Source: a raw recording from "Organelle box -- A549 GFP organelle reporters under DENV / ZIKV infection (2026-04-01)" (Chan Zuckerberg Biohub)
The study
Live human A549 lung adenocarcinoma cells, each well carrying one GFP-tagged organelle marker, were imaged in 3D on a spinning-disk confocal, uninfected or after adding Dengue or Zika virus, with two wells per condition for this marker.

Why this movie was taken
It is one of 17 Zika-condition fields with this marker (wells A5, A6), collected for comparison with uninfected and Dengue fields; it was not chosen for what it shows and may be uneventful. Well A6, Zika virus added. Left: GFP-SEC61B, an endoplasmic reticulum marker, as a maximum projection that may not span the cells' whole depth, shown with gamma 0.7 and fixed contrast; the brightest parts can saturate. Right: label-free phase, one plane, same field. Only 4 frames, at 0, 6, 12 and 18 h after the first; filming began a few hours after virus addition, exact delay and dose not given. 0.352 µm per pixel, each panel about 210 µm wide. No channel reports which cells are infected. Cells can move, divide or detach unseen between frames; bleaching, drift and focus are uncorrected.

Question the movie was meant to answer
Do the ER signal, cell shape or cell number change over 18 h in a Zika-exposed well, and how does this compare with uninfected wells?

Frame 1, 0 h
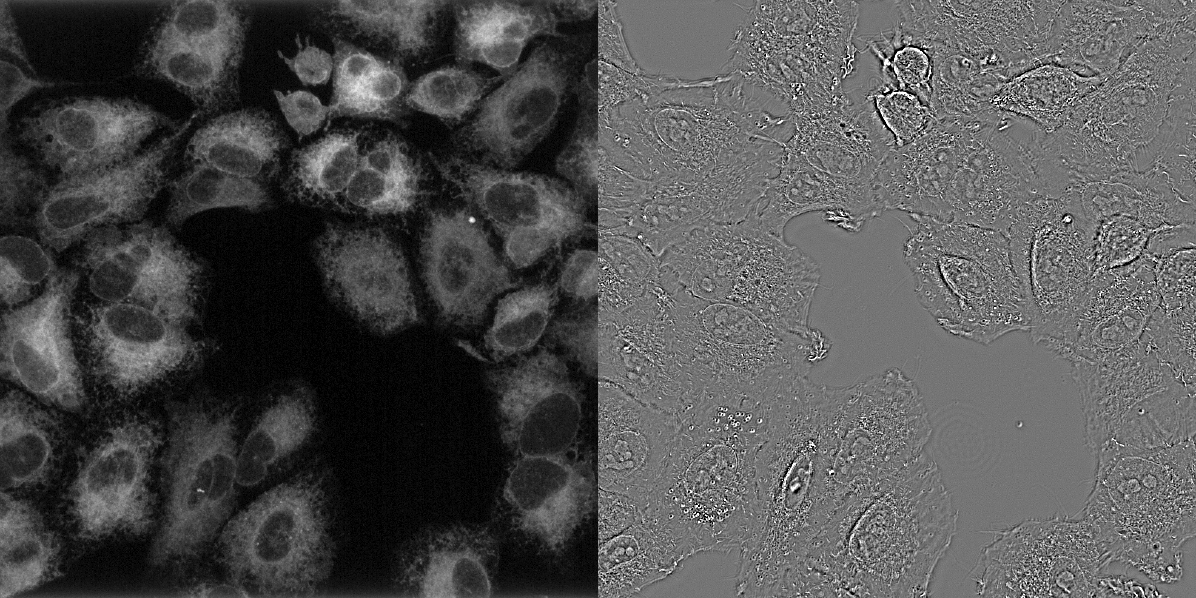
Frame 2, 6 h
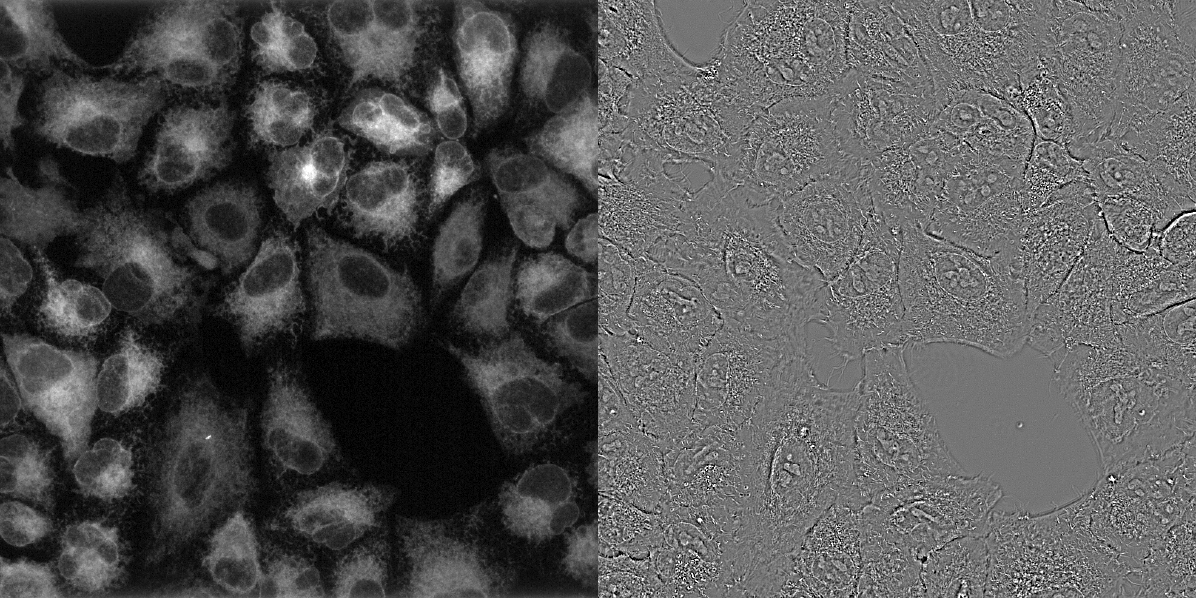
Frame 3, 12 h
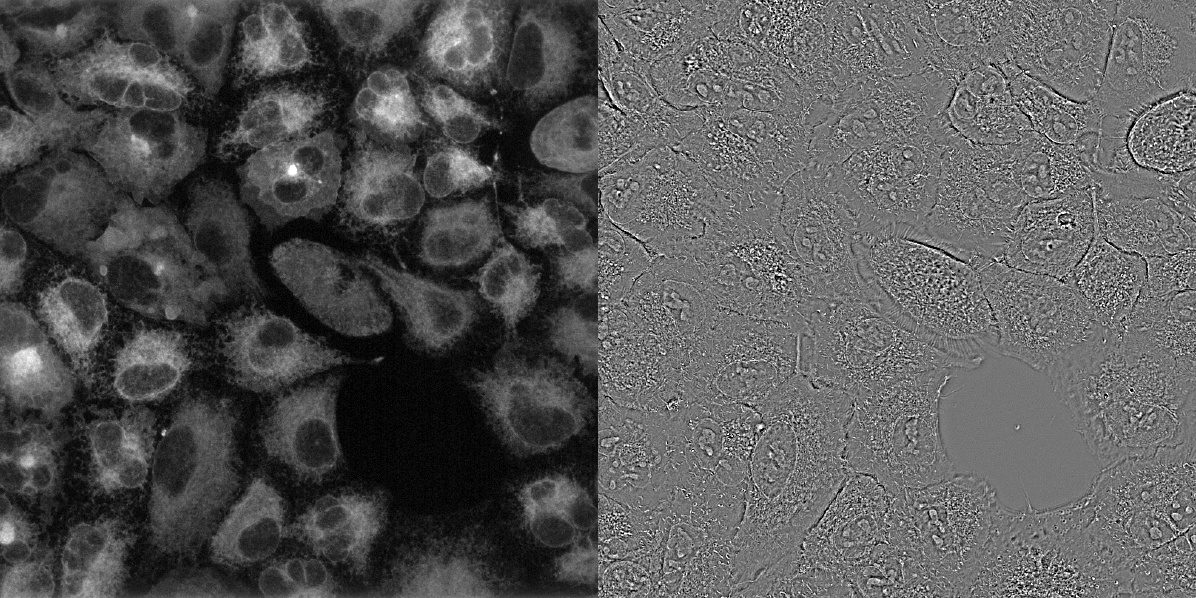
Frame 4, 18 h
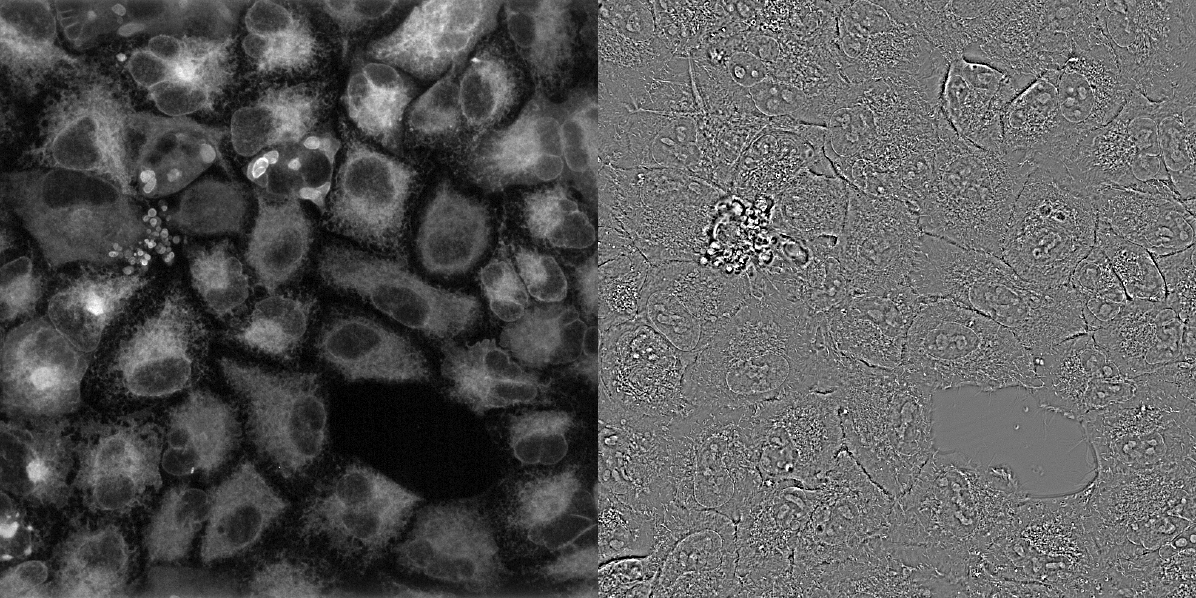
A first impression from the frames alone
A smooth, edge-filling ER texture at 12 h may mark the cells that hold dense ER bodies or fragment by 18 h. Seen: at 12 h three nearby cells share a distinct ER state. Their SEC61B signal is even and non-lacy, it reaches a scalloped or spiky margin, and each holds a juxtanuclear focus. Their neighbours keep lacy ER that thins before the edge. At 18 h roughly the same three relative positions hold two cells with multiple dense bodies and one fragmented cell. Inference: loss of tubular texture could be the step that commits a cell, and a better predictor than the focus alone, because other cells keep a bright juxtanuclear mass with a lacy network. Possible causes are conversion of tubules to sheets, vesiculation below resolution, or release of GFP into the cytosol. Matching across 6 h rests on position only.

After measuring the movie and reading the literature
Smoothed ER with a focus often precedes bodies
In wells given Zika virus, 6 of 7 lung cells whose lacy internal membrane network looked smooth around a bright spot at 12 h appeared to hold dense membrane lumps at 18 h, while 2 of 2 smooth cells without such a spot did not, but the cells were few, chosen with the outcome known and matched only by position.

What is missing comes first. Cells were not tracked between 6 h frames, scoring was not blind, lacy cells with a focus were not fully counted, and nothing marks infection. Prediction and cause are therefore untested.

The endoplasmic reticulum of a flat A549 cell normally shows as a lacy net that thins towards the edge. At 12 h three clustered cells in this Zika-exposed field look different: their SEC61B signal is even, reaches a scalloped margin and surrounds a juxtanuclear focus. At matched brightness their texture is 0.090-0.115 against 0.122-0.195 in five lacy neighbours. The separation is modest. An unmatched patch test failed, lacy cells at other times or fields read 0.103-0.119, and cell A was no smoother in texture at 12 h than at 6 h.

At 18 h the positions of two of the three hold cells with dense ER bodies; the third match, to fragments, is weak. Over three Zika fields in two wells, 6 of 7 followed flat smooth cells with a focus or mass had bodies at 18 h. Smooth cells without a focus gave 0 of 2, and lacy cells with a focus 1 of 2. So smoothness alone does not mark the outcome, and the first reader's claim that it predicts better than the focus is not supported by these counts.

Of four cells traced back to 6 h, texture fell in three and a focus was already clear in three, but focus first with measured smoothing holds in only two. By eye I saw no dense bodies in two uninfected fields, but bright lacy juxtanuclear masses do occur there, and an automatic body counter was not specific. The Dengue cell followed closely gained vacuole-like rings.

The data form could contribute. A maximum projection of a thicker cell hides the mesh, reduced size blurs it, and rounded cells measure as smooth. The three cells look flat in phase, so this is unlikely to be the whole story. Free GFP is disfavoured in the main field (nuclear ratio 0.34-0.47) but not excluded, because a smooth cell in ZIKV2_4 reads 0.74, near the diffuse control at 0.83. Sheets and fine vesicles cannot be told apart.

Perinuclear gathering of ER by Zika and Dengue is published (nearest opened: PMC10754076; also PMC7708840), and ER-linked vacuolating death is known (PMC7508361). What is left as new is a possible smooth stage, in cells with a focus, before dense bodies. Frames every 5-10 min with a viral marker and blind scoring would decide it.

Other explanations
1. Smooth texture is an unrelated property of dim, flat or overlapping cells beside dying ones. For: D and E are the smoothest and show no bodies. Against: 6 of 7 with a focus. ~25%.
2. Thickness, rounding or mitosis flattened by maximum projection. For: rounded and ovoid cells give 0.081-0.087, also seen in uninfected wells. Against: A, B and C look flat in phase. ~20% as main cause.
3. Free GFP or tag in the cytosol. Against: nucleus/cytoplasm 0.47, 0.34, 0.34 in A, B, C, like main-field lacy cells (0.33-0.50), against 0.83 in one diffuse uninfected cell. For: ZIKV2_4 smooth cell gives 0.74, near that control, and some lacy cells also read 0.60-0.85, so the patches are unreliable. Disfavoured, not excluded; ~20%.
4. Sheets or tubular matrix versus vesicles below resolution: not separable here.
5. Wrong matching across 6 h: serious for C, moderate for B and for edge cells.
6. Crowding: Zika fields fill up over time; uninfected fields started sparser, so not fully excluded.
7. Ordinary stress of GFP-expressing cells: no bodies by eye in 2 uninfected fields, a small sample.
(Rivals overlap, so the figures need not sum to 100%.)

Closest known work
NEAREST: PMC10754076 (opened in passages). Live superresolution ER imaging in Zika-infected HeLa cells: networks become sparser and clusters merge into a perinuclear main replication compartment over about 16-28 h; perinuclear replication also stated for Dengue. Same: juxtanuclear ER focus with a changed remaining network. Differs: sparser, not smooth edge-filling ER; no dense bodies or fate in the passages read. LEFT AS NEW: only the possible smooth stage, in cells with a focus, before dense bodies.

PMC7708840 (opened in passages): fixed U87 cells with Sec61beta-GFP; Zika makes a dense central tubular matrix overlapping dsRNA. Same marker; no time order or fate.

PMC7508361 (opened in passages): Zika-infected myoblasts, paraptosis-like vacuolisation with ER dilation; cites Monel 2017 (PMC5470047, could not be opened). No smooth prior state in the passages read.

PMC9640912 (opened in passages): live ER reporter in Dengue-infected U2OS, 20 min frames; no loss of lacy ER in the passages read.

PMC7161947 (opened in passages): review of flaviviruses and ER-shaping proteins; possible mechanism only. PMC13577408 (opened in passages): atlastin-2 in flavivirus replication, A549. PMC13517270 (opened): only references matched. PMC8435300 (abstract only): deranged ER in Zika factories.

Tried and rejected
Small-patch texture without brightness matching: no separation; replaced after seeing this by brightness-matched texture, so the second measure was chosen knowing the first had failed. Whole-field texture map: dominated by gaps and edges. Automatic dense-body counter: at 18 h it gave 69, 62, 112 in Zika, 75 in Dengue, 54 and 20 in uninfected; it fires on ordinary bright ER, so it is not specific and absence in uninfected wells rests on eye only. Edge rays: support only. One uninfected outline (u1_0 250,130) fell mainly on background; nuclear ratios 0.99 (B at 18 h) and 7.97 come from misplaced patches. The first version of this report overstated the nuclear test, the order of events and the link to the virus; these are narrowed here.

